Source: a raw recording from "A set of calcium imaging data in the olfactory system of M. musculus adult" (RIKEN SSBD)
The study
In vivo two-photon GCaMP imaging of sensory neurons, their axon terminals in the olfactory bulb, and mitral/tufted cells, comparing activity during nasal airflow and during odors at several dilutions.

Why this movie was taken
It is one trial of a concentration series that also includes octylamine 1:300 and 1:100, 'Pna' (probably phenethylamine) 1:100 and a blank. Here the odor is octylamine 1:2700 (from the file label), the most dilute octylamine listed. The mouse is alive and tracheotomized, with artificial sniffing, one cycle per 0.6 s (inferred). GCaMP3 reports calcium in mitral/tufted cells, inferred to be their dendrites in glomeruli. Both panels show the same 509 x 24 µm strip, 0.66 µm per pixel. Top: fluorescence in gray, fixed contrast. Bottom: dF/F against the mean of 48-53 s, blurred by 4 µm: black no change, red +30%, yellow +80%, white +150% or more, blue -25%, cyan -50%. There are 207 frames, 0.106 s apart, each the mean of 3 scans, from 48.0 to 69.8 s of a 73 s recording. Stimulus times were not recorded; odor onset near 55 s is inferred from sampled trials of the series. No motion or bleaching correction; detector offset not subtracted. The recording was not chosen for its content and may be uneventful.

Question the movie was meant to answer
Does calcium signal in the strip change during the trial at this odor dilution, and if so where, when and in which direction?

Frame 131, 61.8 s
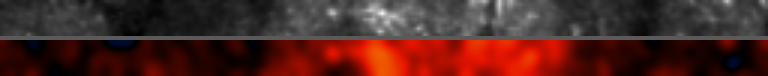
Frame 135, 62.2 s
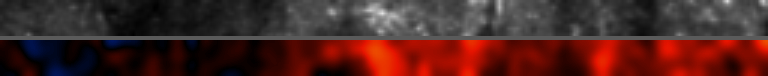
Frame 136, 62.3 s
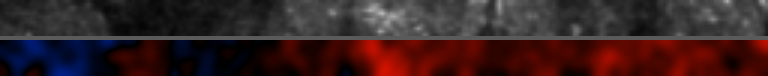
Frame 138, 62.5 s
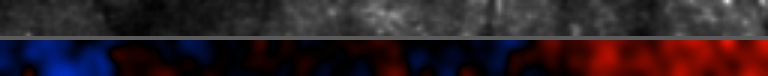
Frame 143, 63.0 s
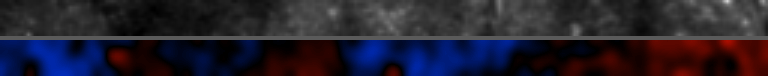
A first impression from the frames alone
The glomeruli that start first at onset are the last to keep their response at offset, within one truncated sniff. In the sniff near 62.0 s the leader still crests at its recent level (about 27%), the core reaches only about 63% instead of 90%, and the late patch and the end beyond the large dim zone fail. If every glomerulus received the same short odor pulse with only a different neural delay, the late ones should still respond, later. Their failure fits odor being cut off mid-sniff, with each glomerulus sampling a different time window, or higher thresholds in the late ones as concentration falls. The second reading would make onset latency a rank of sensitivity, even though the late patch has the largest maximum (inference).

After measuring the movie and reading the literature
Early-starting glomeruli survive the last odor sniff best
In three of three recordings from one mouse, each with a different strength of the same odor, the patch of the smell centre that responded first kept most of its response in the final sniff, while a later patch lost nearly all of it.

Octylamine at 1:2700 drives neighbouring patches of mitral/tufted calcium signal once per 0.6 s sniff for about six seconds. The first reader saw that in the last driven sniff the first-starting patch still responded, the core was reduced, and the late patch and left end failed. The pixels agree: leader 28% against 25% one sniff earlier, core 57 against 79, late patch 28 against 76, left end 8 against 26. With GCaMP decay removed, last-sniff drive is 1.01, 0.59, 0.20 and 0.36 of normal. Earlier sniffs show no such drop, and the separately decoded gray channel gives the same values.

The order leader > core > late patch holds in 3 of 3 octylamine trials, all from one strip in one mouse. Every late-patch column falls below 0.4 (19 of 19, three times) and no leader column does (0 of 24, three times). Across regions 23 of 26 pairs follow onset order. The title still needs narrowing. Onsets span about one frame. The leader itself falls to 0.78 and 0.59 at higher doses. In 1:2700 the right band, the latest starter, grows in the last sniff, which makes it 23 of 31. At 1:100 the late patch was already fading.

The cause is untested: no valve record exists and odor end was never moved within the sniff. Different pure delays of one short pulse are excluded, since late regions do not respond later. I favour odor ending mid-sniff, at about 50%. Loss follows sniff position and not response size, a 27-fold dose does not rescue late regions, and odor start and end lie about ten cycles apart. The support is modest. A simulated weaker sniff explains all or most of the late patch's apparent early end and part of the core's; the core's excess is 4-30 ms, below one frame. Scaled sniffs fit the core better than a hard cut, and half-rise is not earlier. Odor thinning during the sniff remains a real rival, 30%.

Onset order as a rank of sensitivity is weakened: before offset the leader's drive grew with dose while the late patch and left end shrank. One trial per strong dose cannot measure thresholds.

Ordered activation within a sniff, kept across concentration, is known; the nearest paper opened is PMC12236928. I found no report of ordered dropout in the final sniff, but the probable source paper could not be read. This is a repeatable local observation and largely what known sniff timing would lead one to expect. Varying odor end across sniff phase would decide: order changing with phase supports timing, order fixed supports thresholds.

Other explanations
1. FALLING CONCENTRATION (washout) WITH REGION-SPECIFIC THRESHOLDS, 30%, including about 12% for onset latency as a true sensitivity rank. For: scaled sniffs fit better than a hard cut; last-sniff half-rise slightly later; primacy work links early with high affinity. Against: no rescue at 27-fold higher dose, though adaptation could shift thresholds and hide a rescue. Against the rank: before offset, drive in the leader rises with dose (about 26, 69, 87 at 1:2700, 1:300, 1:100) while the late patch falls (117, 69, 46) and the left end falls (58, 22, 0). One trial per dose, all strong, so thresholds were not measured.
2. SAME SHORT PULSE WITH PURE DELAYS, under 5%. Late regions do not respond later in any of three trials.
3. SORPTION OR SLOW ARRIVAL in parts of the nose, about 20% as a contributor, overlapping the above. Not testable.
4. BULB INHIBITION of late regions, about 20% as a contributor. For: right end is below baseline at onset and rises at offset in 1:2700. Against: late patch responded in earlier sniffs under the same inhibition.
5. ADAPTATION OR GCaMP DECAY alone, under 5% at 1:2700 and 1:300 (trend ratio 0.22, -0.01), about 25% for the late patch at 1:100 (79, 63, 44, 31, then 1).
6. DISPLAY, AVERAGING OR MOTION, under 2% (gray-channel check; motion unmeasured).

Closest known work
NEAREST: PMC12236928 (passages opened). Mouse glomeruli start in sequence within a sniff, with order mostly kept across concentrations, attributed to affinity. Same: early-to-late order kept across dose. Differs: it concerns onset; the passages read do not treat the last sniff at odor end. What is left as new is the ordered dropout in that sniff.
PMC5684307 (passages opened): primacy code, earliest glomeruli assumed most sensitive; no offset imaging in the passages read.
PMC8059884 (passages opened): glutamate input with glomerulus-specific latencies, some slow returns after odor end; no truncated-sniff test seen.
PMC6597857 (passages opened): artificial inhalation, diverse latencies and durations; 0.25 Hz inhalations.
PMC6397952 (passages opened): some mitral/tufted cells signal concentration decreases between sniffs; relevant to the right-end rise.
PMC6768483 (passages opened): glomerular sequence over about 200 ms after inhalation; no offset order seen.

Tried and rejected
Went against my reading: the early centre of the late patch, which a simulated weaker sniff reproduces; a single hard cut, worse than scaling for core and left end; last-sniff half-rise often later, not earlier; right band and right end growing in 1:2700; leader down to 0.59 at 1:100. In 1:2700 the leader also shows 8-12% sniff-locked responses after offset, so its full last response may not be all odor, though it has no peak in the very next sniff.
Rejected: pure delay; response size as predictor (one correlation of three is moderately positive, 0.44); GCaMP decay as sole cause. Unusable: right-end onset (below baseline), left-end ratios at 1:100 (silent). The first column analysis stopped on a coding error and was redone. Could not be run: valve timing, varied offset phase, repeats per dose, other mice.

